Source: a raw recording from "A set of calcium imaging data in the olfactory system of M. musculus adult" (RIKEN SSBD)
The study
Two-photon GCaMP imaging in living adult mice of olfactory sensory neurons and of mitral/tufted cell dendrites in bulb glomeruli, under controlled nasal airflow. Across trials the airflow rate, odor, dilution, and periodic versus continuous airflow are varied.

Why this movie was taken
It is one trial of a concentration series in a tracheotomized mouse, imaging mitral/tufted cells (dendrites in glomeruli, inferred) with GCaMP3. The odor is a mixture containing benzaldehyde at 1:8100 (inferred from the label 'Bzmix8100'; 'Val' in the file name is not explained and proportions are unknown). Artificial sniffing has one cycle per 0.6 s (inferred). Stimulus times are not recorded; odor onset near 55 s is inferred from other sampled trials of the series. Both panels show the same 509 x 24 µm strip, 0.66 µm per pixel, enlarged 3x. Top: fluorescence in gray, lightly smoothed. Bottom: dF/F against the mean of 48-53 s, blurred by 4 µm: black no change, red +30%, yellow +80%, white +150% or more, blue -25%, cyan -50%. The 207 frames are 0.106 s apart, each the mean of 3 scans, covering 48.0-69.8 s of a 73 s recording. There is no motion or bleaching correction, and detector offset is not subtracted. The trial was not chosen for its content and may be uneventful.

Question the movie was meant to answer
Does fluorescence in this strip change around the inferred odor time at this dilution, and if so where, in which direction, with what time course, and with any relation to the sniff cycle?

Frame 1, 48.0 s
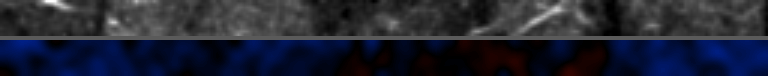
Mitral and tufted cells, the bulb's output neurons, are being watched here through GCaMP3, which brightens as calcium enters their dendrites. Each typically sends one apical dendrite into a glomerulus, where its tuft receives glutamate from sensory axons sharing one odorant receptor, while periglomerular and short-axon cells shape or suppress that input. In this tracheotomized mouse the lungs are uncoupled from the nose, so artificial sniffs, about one per 0.6 s, set when odor and airflow reach the epithelium. Airflow alone can drive some sensory neurons in other work, so sniff-locked calcium could precede odor. The trial asks which glomeruli the dilute benzaldehyde mixture excites or inhibits.

The strip crosses several patches of mottled neuropil, probably glomerular tufts, separated by dark gaps that likely hold unlabelled juxtaglomerular cells or vessels. A bright oblique process in one patch is probably a dendrite.

The dendrites are in their pre-odor state, some 7 s before the inferred onset. Calcium signal sits modestly below its 48-53 s average in the outer patches and slightly above it around the oblique process. This could be sniff phase or spontaneous activity differing between glomeruli, but noise or slight tissue movement could produce it too, and one frame cannot separate them.

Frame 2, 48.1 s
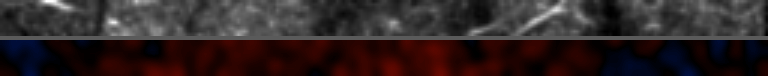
Calcium in the tufts may have risen slightly and almost together, still about 7 s before the inferred odor. Within 0.1 s most of the strip moves from just below its 48-53 s average to just above it, most clearly in the left-hand and central neuropil, while both ends return only to about baseline or stay slightly below.

If this is neural, airflow in one artificial sniff probably drove mechanosensitive sensory axons, whose glutamate depolarized many tufts at once. GCaMP3 can begin to brighten that fast. However, the shift is small and also crosses the dim zones between patches, which a glomerulus-specific input would not readily explain, so a slight change in focus as the tissue pulsates fits equally well. The oblique process keeps its shape and place, which argues against large sideways movement but not a small axial one.

The earlier contrast between the outer patches and the process's surroundings did not persist, so it gives little evidence of glomerular differences. A repeat every 0.6 s would favor a sniff-linked source.

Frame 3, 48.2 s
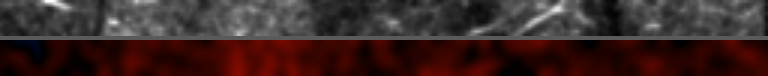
Calcium in the tufts stays slightly raised and now does so across nearly the whole strip, which fits one weak, shared depolarization before odor better than single-frame noise. The right-hand neuropil, at or below its 48-53 s average a moment ago, has joined, and the rise is now clearest in the bright patch left of centre, at roughly 10-15%. The central neuropil that led at 48.1 s has eased slightly, and only the far left end lags.

If airflow is the cause, the later patches could receive sensory input later in the sniff; in other work, glomeruli differ in sniff latency by tens to hundreds of milliseconds. The apparent order is no larger than frame-to-frame flicker, though, so I would not read it as a sequence. The dim gaps brighten too, so contaminating out-of-focus signal or axial tissue movement remains possible. A sniff-driven rise should fall within the next few frames and then recur.

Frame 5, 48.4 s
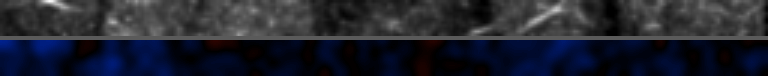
The shared brightening of the tufts is over within about 0.2 s, and most of the neuropil now sits slightly below its 48-53 s average. At 48.3 s it had already gone from the far left and the dark gap before the oblique process, while the bright patch left of centre and the right-hand neuropil were still about 4-6% up. The far left neuropil, the left part of the bright patch and the area around the oblique process are now lowest, at about 5% down.

The predicted fall has come, and its speed does not exclude calcium. GCaMP3 releases calcium with a half-time near 130 ms at body temperature (PMC4630588), and the reference is an average that would include any sniff peaks, so tufts can drop below it between sniffs without losing all their signal. Slight axial tissue movement could look the same, since the dim gaps follow too. The dip does not establish inhibition either. Part of the patch left of centre might hold a slightly longer transient, but one cycle cannot show that.

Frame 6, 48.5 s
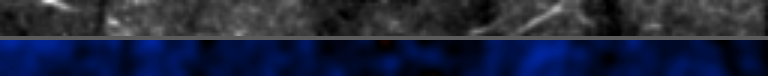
The tufts are still in the low phase of their pre-odor fluctuation, and it has deepened slightly. Nearly the whole strip now lies below its 48-53 s average, most clearly in the neuropil beside the oblique process, at roughly 9% down, while the central neuropil stays closest to average. The process itself keeps its position, so a sideways shift is unlikely to explain the drop.

A trough need not mean inhibition: if each sniff lifts calcium briefly, the average includes those peaks and the tufts fall below it between them. The decline since 48.2 s has taken about 0.3 s, half a sniff, which is slow enough for GCaMP3 to follow a sniff-driven calcium transient. An axial movement of the same rhythm would look similar, so neither cause is favored yet. The tissue around the process was at about average at 48.0 s and is now lowest, so that state has not recurred. Sniff-linked input predicts another rise near 48.7-48.8 s.

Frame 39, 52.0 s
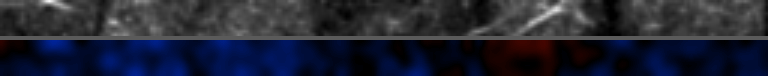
The tufts keep a steady sniff rhythm around their pre-odor baseline, about 3 s before the inferred odor. The rise expected near 48.8 s came, and others followed every 0.60 s up to 51.8 s, swinging about 6-7% either side of average in the brighter neuropil, with no sustained change in resting calcium. The present slight dip is one of the troughs.

Airflow probably drives part of this. In anesthetized mice without odor, about two thirds of tufted and a fifth of mitral cells show sniff-locked calcium (PMC7378796). The ripple also appears in the process and faintly in the dark gaps, in proportion to their brightness and without sideways shift, so a small axial pulsation locked to the airflow remains possible.

The patch around the oblique process is ending a somewhat longer rise: it reached about 12% at 51.8 s and stayed near 10% at 51.9 s after the left and central neuropil had returned to baseline. At 51.2 s it peaked with the others at about 11%, so one lagging cycle is weak evidence that its glomerulus receives extra input.

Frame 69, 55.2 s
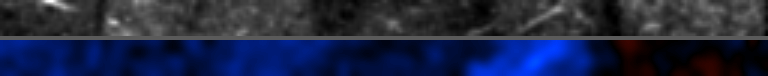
The dendrites around the oblique process have sunk to about 18% below baseline, and to 25% along the process itself, the largest departure so far. The patch began to decline near 53 s, averaged about 10% down by 54.8 s and deepened further by 55.2 s, so odor cannot explain its start unless it arrived early. Less tonic or airflow-driven glutamate, or periglomerular inhibition, could lower calcium in one glomerulus.

A focus change is possible but poorly supported: the process keeps its width and place as it dims, and the neuropil around it dims almost as much.

The sniff rhythm continues across the strip every 0.6 s. The process's patch joins it, rising with its neighbours near 54.7-54.8 s on a falling baseline. The mild dip elsewhere now is largely the next sniff trough. The patch therefore still receives the shared sniff-linked influence while its average level drops. No odor-evoked excitation is evident yet.

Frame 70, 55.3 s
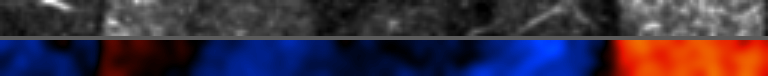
The mitral and tufted dendrites of the right-hand glomerulus have probably begun an odor response: their calcium jumps from about baseline to roughly 40% above it within 0.1 s, about six times the earlier sniff ripple. The rise fills the neuropil to the strip's end and stops at the dark gap beside the process's patch, as expected if sensory axons sharing one receptor released glutamate onto all the tufts there together. The same fine mottling brightens in place, so a focus shift is unlikely to explain it.

The left part of the patch left of centre, set off by a faint border, rises to only about 4% above baseline, no more than in its pre-odor sniffs, so it shows no odor excitation yet. The rest of that patch stays about 12% down and the process's patch about 18% down, and neither makes the rise that opened earlier sniffs. That could mean less airflow-driven input or lateral inhibition, but one frame cannot show it, and the process's deficit came first.

The jump matches the inferred odor onset and falls close to one sniff after the 54.8 s rise. Whether it persists or repeats with later sniffs will test this.

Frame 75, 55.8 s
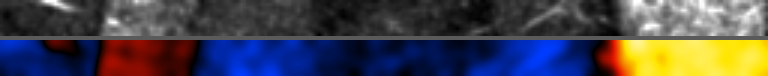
The right-hand glomerulus's mitral and tufted dendrites are responding to a second sniff, which supports an odor response. Their calcium climbs from about 40% to nearly 70% above baseline by 55.4 s, sags to roughly 55% at 55.6 s, then rises to about 90% by 55.8 s, close to one sniff period after the first jump. Each odor pulse probably releases a fresh burst of glutamate from the sensory axons; calcium and GCaMP3 have not recovered in between, so the second response builds on the first.

The left-of-centre glomerulus follows the same rhythm more weakly: it dips to about 5% below baseline at 55.6 s, then reaches 13% across its width, roughly twice its usual pre-odor peak. It may be weakly odor-driven.

The neuropil just beyond it has sunk to about 16-18% below baseline, and the process's patch stays 15-19% down. Both skipped the sniff rise due near 55.4 s, which one shared tissue movement would not readily explain. Lateral inhibition is possible, but so is reduced airflow-driven glutamate: in other work, suppressed mitral/tufted calcium was nearly always accompanied by less glutamate (PMC8059884).

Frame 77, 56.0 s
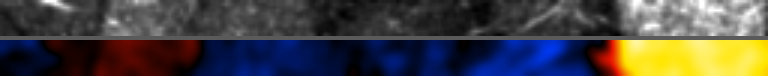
The right-hand glomerulus's mitral and tufted dendrites pass the peak of their second-sniff response: calcium reaches about 100% above baseline at 55.9 s and is 95% at 56.0 s, with the same sharp border. Sensory glutamate may still be depolarizing the tufts, but calcium clearance and GCaMP3 unbinding would also keep the signal high for 0.1-0.2 s.

The left-of-centre glomerulus peaks with it near 14% at 55.9 s, then eases to about 8% by 56.0 s. Its weaker input has probably already waned after the sniff, as it did before 55.6 s, although a change this small could include movement.

The neuropil just beyond it recovers from about 16% to 8% below baseline, mostly within 0.1 s, so it is still rising as the neighbouring glomerulus falls. Before odor the two moved almost together, so this may be a delayed sniff response on a lowered baseline rather than inhibition deepening with excitation. The process's patch stays about 13% down. A third odor pulse should lift the excited glomeruli near 56.4-56.5 s.

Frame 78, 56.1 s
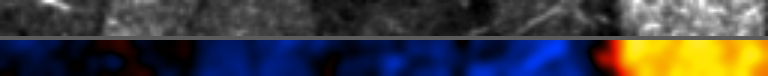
The odor-excited dendrites are falling toward the trough after the second sniff, with calcium probably being cleared as sensory glutamate release pauses. The right-hand glomerulus slips from about 95% to 76% above baseline, unevenly across its tufts, while its border stays put. A loss of that size in 0.1 s is within what GCaMP3 decay allows, and a similar sag came at 55.6 s, roughly one sniff earlier.

The left-of-centre glomerulus returns to about baseline. The reference is an average across earlier sniff peaks and troughs, so this does not mean that its whole calcium signal has gone, and with a GCaMP3 half-time near 130 ms at body temperature (PMC4630588) the 0.2 s fall does not require movement. Waning input after the sniff remains a reasonable reading, although movement locked to the sniff could add to it. The neuropil beyond it and the process's patch dip by only 1-2%. Nothing here singles out inhibition.

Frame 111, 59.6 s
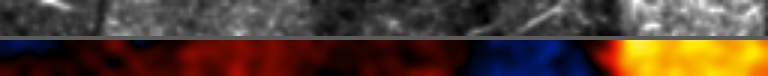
The right-hand glomerulus's mitral and tufted dendrites are still responding about 4 s after onset, but at a declining level. Each sniff adds a similar swing of about 17% either side of the mean, so odor probably still renews glutamate release every cycle, while successive peaks fall from about 100% at 55.9 s to 82% at 59.5 s and troughs from 63% to 47%. That is modest adaptation, in the sensory axons or the bulb circuit. They are now easing to about 70%.

The left-of-centre glomerulus swings between slightly below baseline and about 12% above, with peaks roughly twice their pre-odor height, so any odor drive there is weak. The neuropil just beyond it has recovered from its deficit to sniff peaks of 13-15% above baseline, which argues against sustained inhibition there. Those peaks now come about 0.1 s after its neighbour's in every sniff, though the two rippled almost together before odor. A lasting, glomerulus-specific delay suggests neural timing more than shared movement.

The process's patch averages about 10% down, with its sniff ripple roughly halved. Because most of the strip dips near 59.2-59.3 s, sniff-locked movement may still add to the ripple, but not readily to the right-hand glomerulus's sustained, sharply bounded elevation.

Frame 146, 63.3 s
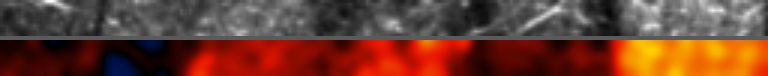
The right-hand glomerulus's mitral and tufted dendrites have left the sniff-driven phase but keep calcium about 58% above baseline, with the same sharp border. Clear sniff peaks continued until 61.2 s; calcium then sank to 36% near 61.6 s and climbed again to about 60% by 62.3 s without a sniff-sized peak. Its remaining ripple, only 3-4% either side, now runs opposite to the rest of the strip.

The other dendrites changed at the same moment. Between 61.65 and 62.0 s the process's patch went from 7% below to 22% above baseline, the neuropil beyond the left-of-centre glomerulus from 8% to 34%, and the central neuropil, creeping up since about 60 s, from 17% to 36%, then almost 50% by 62.5 s. Their sniff ripple regained about its pre-odor timing and at least its pre-odor size. Odor delivery therefore probably ended near 61.5 s. Lingering odorant or persistent circuit activity could hold up the right-hand glomerulus, while the others rebound or respond to returning clean airflow.

The central patch now cycles between about 28% and 46%. Its ring-like structure was present faintly before and is mainly brighter, and the process has not sharpened, so calcium probably explains much of the gain; a sideways drift of about 0.2-0.3 µm could add to it.

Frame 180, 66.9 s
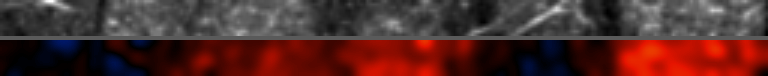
The mitral and tufted dendrites of the right-hand glomerulus are losing their odor response: calcium has fallen from nearly 60% to roughly 25% above baseline, almost steadily over 3.6 s. GCaMP3 unbinding takes a fraction of a second, so the slow decline probably follows waning glutamate input or lingering circuit activity rather than indicator decay alone. In other work, glutamate onto some mitral/tufted glomeruli also returns slowly after odor ends (PMC8059884).

Its small sniff ripple stays inverted: it reaches 34% at 66.4 s, when nearly all other tissue is low, and 23% at 66.7-66.8 s as the rest peaks. Sniff-timed inhibition or altered input could do this. The border holds, but the fine mottling no longer matches its earlier pattern as closely, so a small axial shift could also reverse the ripple; it would not readily explain the whole decline.

The central neuropil still cycles at about 15-35% above baseline, and the neuropil beyond the left-of-centre glomerulus between about 7% and 25%. Both wane more slowly than the right-hand glomerulus, which could mean slower local drive, though a lasting shift in focus may contribute.

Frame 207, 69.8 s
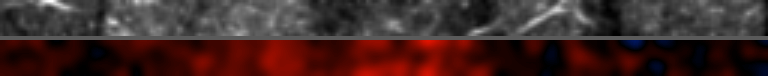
The right-hand glomerulus's mitral and tufted dendrites have recovered: their calcium, about 25% above baseline at 66.9 s, has stayed within 10% of it since about 69.0 s. Sensory glutamate release has probably faded as odor cleared, letting calcium extrusion and GCaMP3 unbinding finish. The border remains while the elevation disappears, which supports a reversible calcium response. The fine mottling differs somewhat from its pre-odor pattern, so a small focus change may have accompanied it. I see no clear undershoot, so nothing suggests rebound inhibition.

The central neuropil stays about 10-25% up through the sniff cycle, averaging near 15%, less than half its level at 63 s. A slower response may be fading there, but lasting focus drift could account for the remainder.

The left half and the process's patch dip at 69.4-69.5 s and rise by 69.7-69.8 s, while the right-hand glomerulus does slightly the reverse. Before odor it rippled in step with them, so the reversal has outlasted its odor response. A shifted focal plane or a lasting change in how airflow drives or inhibits this glomerulus could cause it. Only the right-hand response is convincingly odor-evoked excitation.

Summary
Mitral and tufted dendrites gather in glomeruli, each receiving glutamate from sensory axons that share one odorant receptor; GCaMP3 reports the calcium that follows. From 48 to 55 s the whole strip rippled in step every 0.60 s, about 6-7% either side of average in bright neuropil. Airflow can drive such sniff-locked calcium without odor (PMC7378796), but axial movement locked to the airflow could contribute.

At 55.3 s the right-hand glomerulus jumped to about 40% above baseline, reached 100% by 55.9 s, and rippled with the sniffs until 61.2 s while its peaks declined to below 80%. Repeated glutamate release, partly summed by calcium clearance and GCaMP3 unbinding, probably explains this. The process's patch had been sinking since about 53 s; it and the neuropil beyond the left-of-centre glomerulus then dropped to about 18% down and skipped a sniff peak. The latter recovered within about 2 s, with its sniff peaks delayed by 0.1 s.

Near 61.5 s everything switched together. The right-hand glomerulus lost its large ripple but held about 60%, then declined to near baseline by 69 s. The process's patch, central neuropil and neuropil beyond the left-of-centre glomerulus rose within 0.4 s and regained their pre-odor sniff timing. Odor delivery probably ended there, about 6 s after onset.

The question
Largely yes. Fluorescence clearly increases in the right-hand glomerulus: 55.3 s shows abrupt onset, 55.9 s the peak, 59.6 s persistence, and 66.9 and 69.8 s recovery. Its sharp border and mottling that brightened in place support an odor response at this dilution, although onset was inferred. Left-of-centre excitation is weak, with sniff peaks about twice their pre-odor height.

The response follows the 0.6 s sniff, with swings of about 17% either side of the mean against 6-7% before odor. Decreases occur too, but the largest began before the inferred onset, so inhibition remains unproven. One trial without recorded stimulus times, a no-odor control or motion correction cannot establish absolute sniff phase or which mixture component acts.

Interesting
1. After about 62 s the right-hand glomerulus's residual ripple runs opposite to all other tissue, although it was in step before odor, and it stays reversed after recovery. Confidence in the reversal is high, in its cause low: sniff-timed inhibition, altered airflow drive or a small focus shift. Record airflow and image several depths.

2. The process's patch, the central neuropil and the neuropil beyond the left-of-centre glomerulus rise together at 61.7-62.0 s, as the right-hand ripple ends; the central neuropil reaches nearly 50% and stays about 15% up at 69.8 s. This could be release from suppression, an off-response or returning clean airflow. Confidence is moderate that it is neural, since the process does not change width, but the tissue drifted slightly. Repeat with a structural red marker and blank trials.

3. The right-hand glomerulus's peaks fall by about a fifth from 55.9 to 59.5 s while each sniff's swing stays the same, suggesting modest adaptation of the sustained part. After the switch it takes some 7 s to recover, too slow for GCaMP3 alone. Image sensory-axon glutamate alongside tuft calcium, with recorded odor timing.

